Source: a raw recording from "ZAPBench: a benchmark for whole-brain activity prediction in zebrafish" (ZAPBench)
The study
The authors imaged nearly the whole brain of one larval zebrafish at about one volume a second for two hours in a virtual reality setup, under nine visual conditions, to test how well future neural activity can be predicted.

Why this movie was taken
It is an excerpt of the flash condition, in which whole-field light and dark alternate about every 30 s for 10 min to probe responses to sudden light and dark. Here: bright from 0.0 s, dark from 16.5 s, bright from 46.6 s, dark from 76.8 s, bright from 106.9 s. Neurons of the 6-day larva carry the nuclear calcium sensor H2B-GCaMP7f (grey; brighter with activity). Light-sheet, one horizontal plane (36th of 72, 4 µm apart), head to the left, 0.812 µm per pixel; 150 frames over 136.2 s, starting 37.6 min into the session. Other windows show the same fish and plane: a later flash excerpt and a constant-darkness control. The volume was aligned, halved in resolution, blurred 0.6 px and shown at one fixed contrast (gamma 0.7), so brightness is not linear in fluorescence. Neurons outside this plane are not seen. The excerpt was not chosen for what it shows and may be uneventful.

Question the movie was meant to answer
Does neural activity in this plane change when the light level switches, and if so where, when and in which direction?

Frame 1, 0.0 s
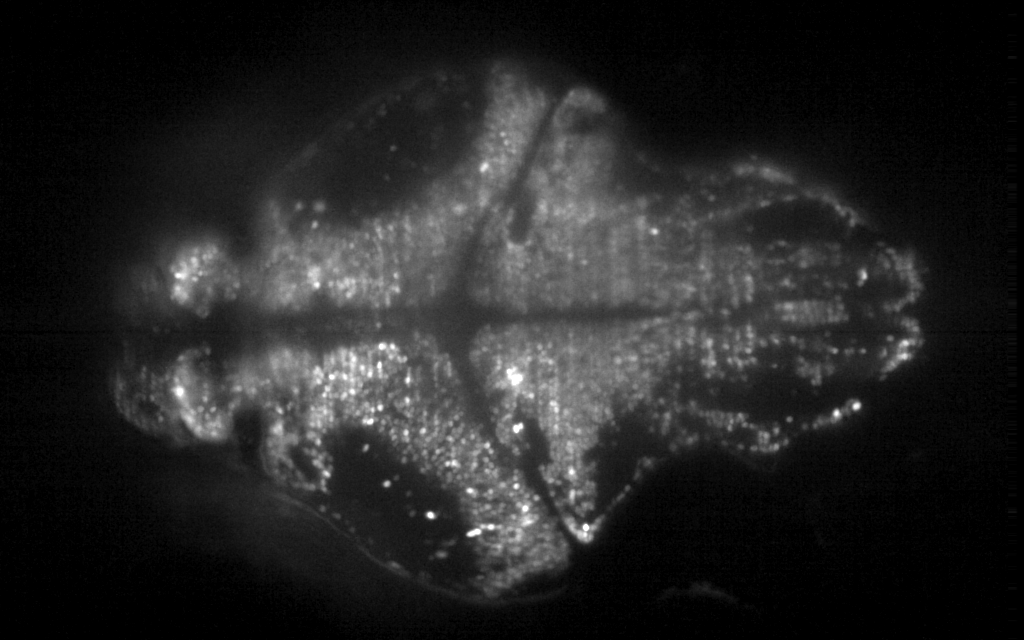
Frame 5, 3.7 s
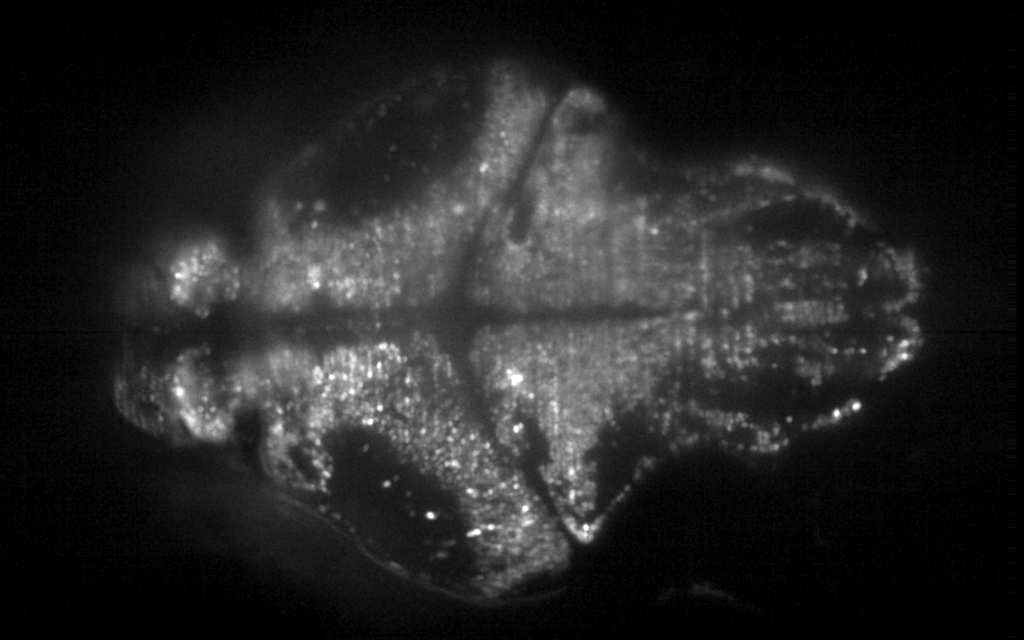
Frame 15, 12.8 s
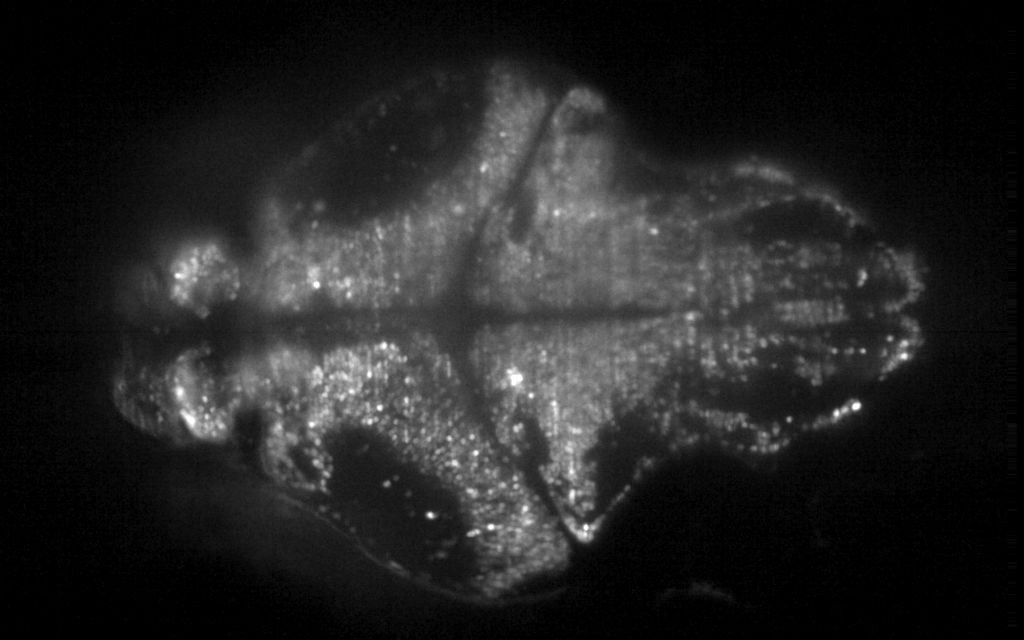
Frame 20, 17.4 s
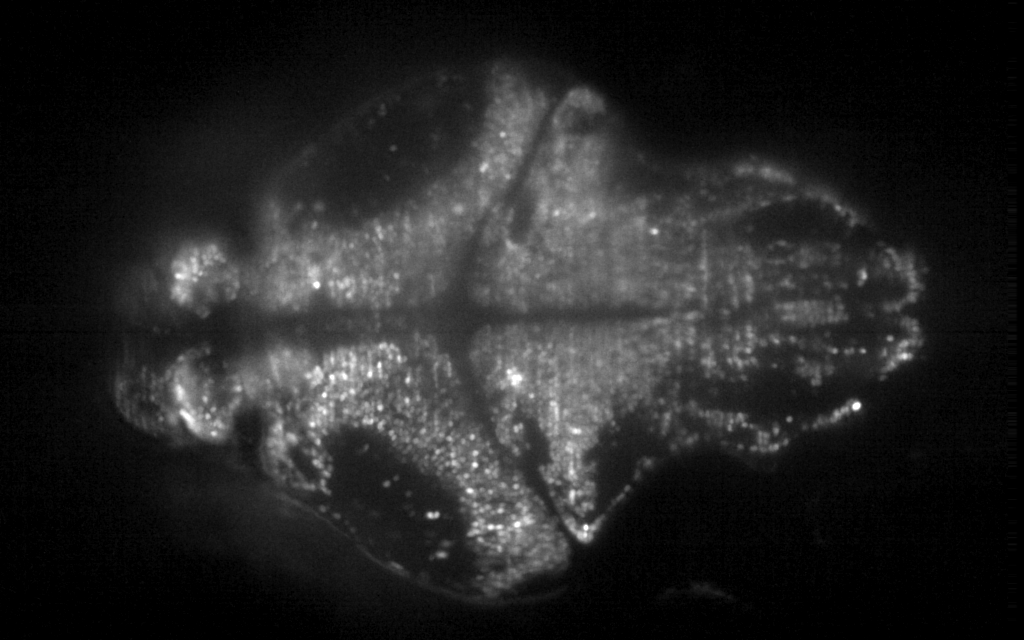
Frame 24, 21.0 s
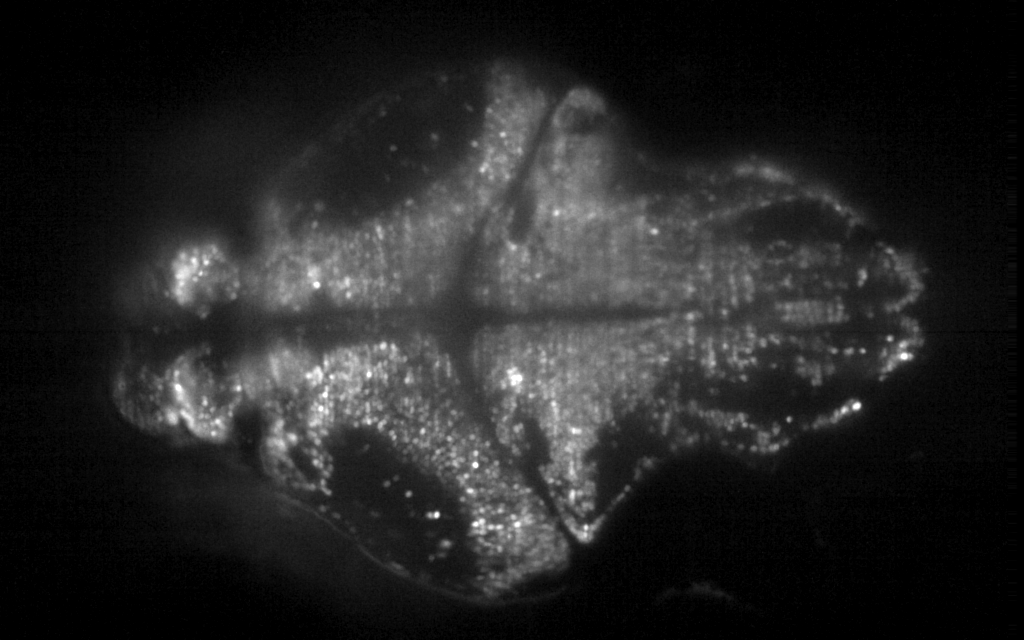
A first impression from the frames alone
The left-right hindbrain alternation seems to run slightly ahead of the flash cycle instead of staying locked to it. Seen in frames: the group loses its signal sharply at 27.4-29.3 s (about 11 s into dark), then from about 82 s (about 5 s into dark), then mainly after 132 s, while the light is still on. Its rises come about 4-6 s after the first light return and 2-4 s after the second. Each event therefore falls earlier in the light cycle than the one before, and the second active spell looks shorter. A fixed delayed response to light would keep its phase. Inference: an internal alternator with a natural period somewhat under 60 s, only weakly pulled by the flashes, would drift like this. The note that one rise in the later excerpt began some 8 s before light points the same way. A known larval hindbrain oscillator is entrained by light cycles but runs faster, so identity is open. Only two to three cycles are visible and H2B-GCaMP7f blurs the end of firing.

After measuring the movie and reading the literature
Hindbrain switch follows light onset, not drifting clock
In one larval zebrafish, two opposed groups of hindbrain neurons swapped activity about 5 to 7 seconds after the light came on in all four light returns filmed, so the apparent drift against the light cycle in the first clip is better explained as scatter in when the activity fades than as a free-running internal clock.

The first reader saw a hindbrain group and its partner across the midline take turns being active and thought the alternation ran ahead of the flashes, like an internal clock with a period under 60 s. The alternation is real: with regions picked only from the dark movie, the two sides anticorrelate at -0.88 and -0.89 in the flash movies and -0.41 in darkness, and image motion is at most 0.1 pixel within movies.

The drift is not supported. In the first movie the fades do come earlier each time, 39, 29 and 23 s after light-on, and the second rise is 1.6 s earlier than the first. The later flash movie, about three cycles on, tests whether that continues. There the rises come at 7.1 and 7.4 s, against 7.0 and 5.4 s before, and the fades at 28 and 36 s. Neither series has a trend, though with four rises and five fades only a large one would show. The first movie alone fits 55 s, the second 68 s, both together the 60 s flash period. A 55 s clock happens to predict the one extra rise, but not the other two; a 58.5 s clock misses those by 5 and 8 s.

What is seen is a switch to the same side after 4 of 4 light-ons, absent at 2 of 2 dummy times in darkness (circular-shift p 0.0012), and stable to region choice and display scaling. Against it, 1 of 5 rises started in the dark, 6 s before light: the pair also flips by itself. Fades are gradual and scattered. Before each switch the other, already active side rises briefly, 4 of 4, noticed after the fact.

The cause is untested, as no turns or gaze were recorded. The nearest known result is PMC5608914: a rostral hindbrain oscillator with opposite-signed rhombomere 1 and 2-3 clusters, phase-locked by whole-field light. The match is by position and sign only. There, 60 s cycles gave about two oscillations per stimulus and flashes could drive either side; here intervals are 58.5 and 62 s with one short exception, always to one side. In one fish that may be individual bias, uneven illumination, a favoured turn, or simply light flipping the current state. The source record does not report this; the full arXiv paper could not be read. All ten cycles with recorded turns would decide.

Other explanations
1. Clock with period below 60 s, weakly pulled and drifting (the reader's). For: window1 fades 39, 29, 23 s; window1 alone fits 55 s; a 55 s clock predicts a window2 rise at 37 s, near the extra one at 40.2 s. Against: that clock's next rise, 92 s, is absent and rises at 52.1 and 114.3 s are unpredicted; a 58.5 s clock misses by 4.6 and 8.3 s, the flash period by about 1 s; rises keep their phase. About 0.06.
2. Oscillator truly entrained 1:1, its own rhythm shaping the fades. For: entrainment is known (PMC5608914); self-flips seen. Against: published 1:1 range about 20-40 s, two oscillations per stimulus at 60 s. Not separable with four light-ons. About 0.12 as a distinct account.
3. Motor route: light-on evokes a turn or gaze shift to a preferred side and the group follows. For: ~5 s lag, one side. Against: published individual turn bias is in the dark, not in light (PMC8685292). Untested; compatible with the best explanation.
4. Rhombomere-1 heading network (PMC10166860). For: position, sustained opposed activity. Against: reported not modulated by visual input; a light-evoked turn could still move it. About 0.15-0.2 for the anterior cluster.
5. Brain-wide light response leaking in. Tectum-area ROIs also brighten after light-on (0.008-0.067). Against: L and U change in opposite directions, and by more, with or without normalisation. About 0.03.
6. Motion, bleaching, gamma. About 0.02.
7. Calcium decay lengthens fades; it shifts fade times but does not remove the window1 order.

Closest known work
NEAREST: PMC5608914 (Wolf 2017, opened): self-oscillating rostral hindbrain pair, period ~20 s; rh2-3 clusters ipsiversive and rh1 clusters contraversive to gaze; symmetric flashes reinforce the side already or about to be active; alternating light-on/off at 10-60 s gives phase-locking, 1:1 at about 20-40 s and two oscillations per stimulus at 60 s. Same: antiphase groups, opposite-signed neighbours, phase-locking to whole-field light. Left as new, in one fish only: the same side after 4 of 4 light-ons, and roughly one alternation per 60 s cycle (rise intervals 58.5 and 62.2 s, with one 11.9 s exception).
PMC10171858 (opened): ARTR metastable left/right states driven by one-eye light; not symmetric steps.
PMC4841782 (Dunn 2016, opened): ARTR tied to chains of same-side turns; no flash cycles in the passages read.
PMC10166860 (opened): rh1 heading network, not visually modulated.
PMC12963418 (opened): anterior hindbrain integrates motion and lateral luminance.
PMC8685292 (opened): individual turn bias after light-off, behaviour only.

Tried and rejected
Drift by rise and fade slopes: no trend. Free-clock extrapolation. Cross-window lag. Light-on step against circular shifts and dummy dark times; ROI, normalisation and gamma variants; other regions. Caudal midline moves opposite (-0.068 to -0.082), so L is not a global rise. Dark autocorrelation: no convincing period. Single nuclei: 40 spots, 65-90% brighter per light-on, 55% after all four.
Could processing have produced it? Gamma and normalisation did not; half resolution and blur cannot create opposite signs on two sides. Excerpting did matter: window1 alone suggests a drift that window2 does not continue. The half-rise search runs -2 to +20 s around light-on and so favours finding a rise; the step test with shifted schedules does not depend on it. One plane misses most of the circuit.
Limits: only 4 light-ons filmed; ~181 s gap rests on start times rounded to 0.1 min plus matching stimulus phase; dark control is over an hour later and may be another state.

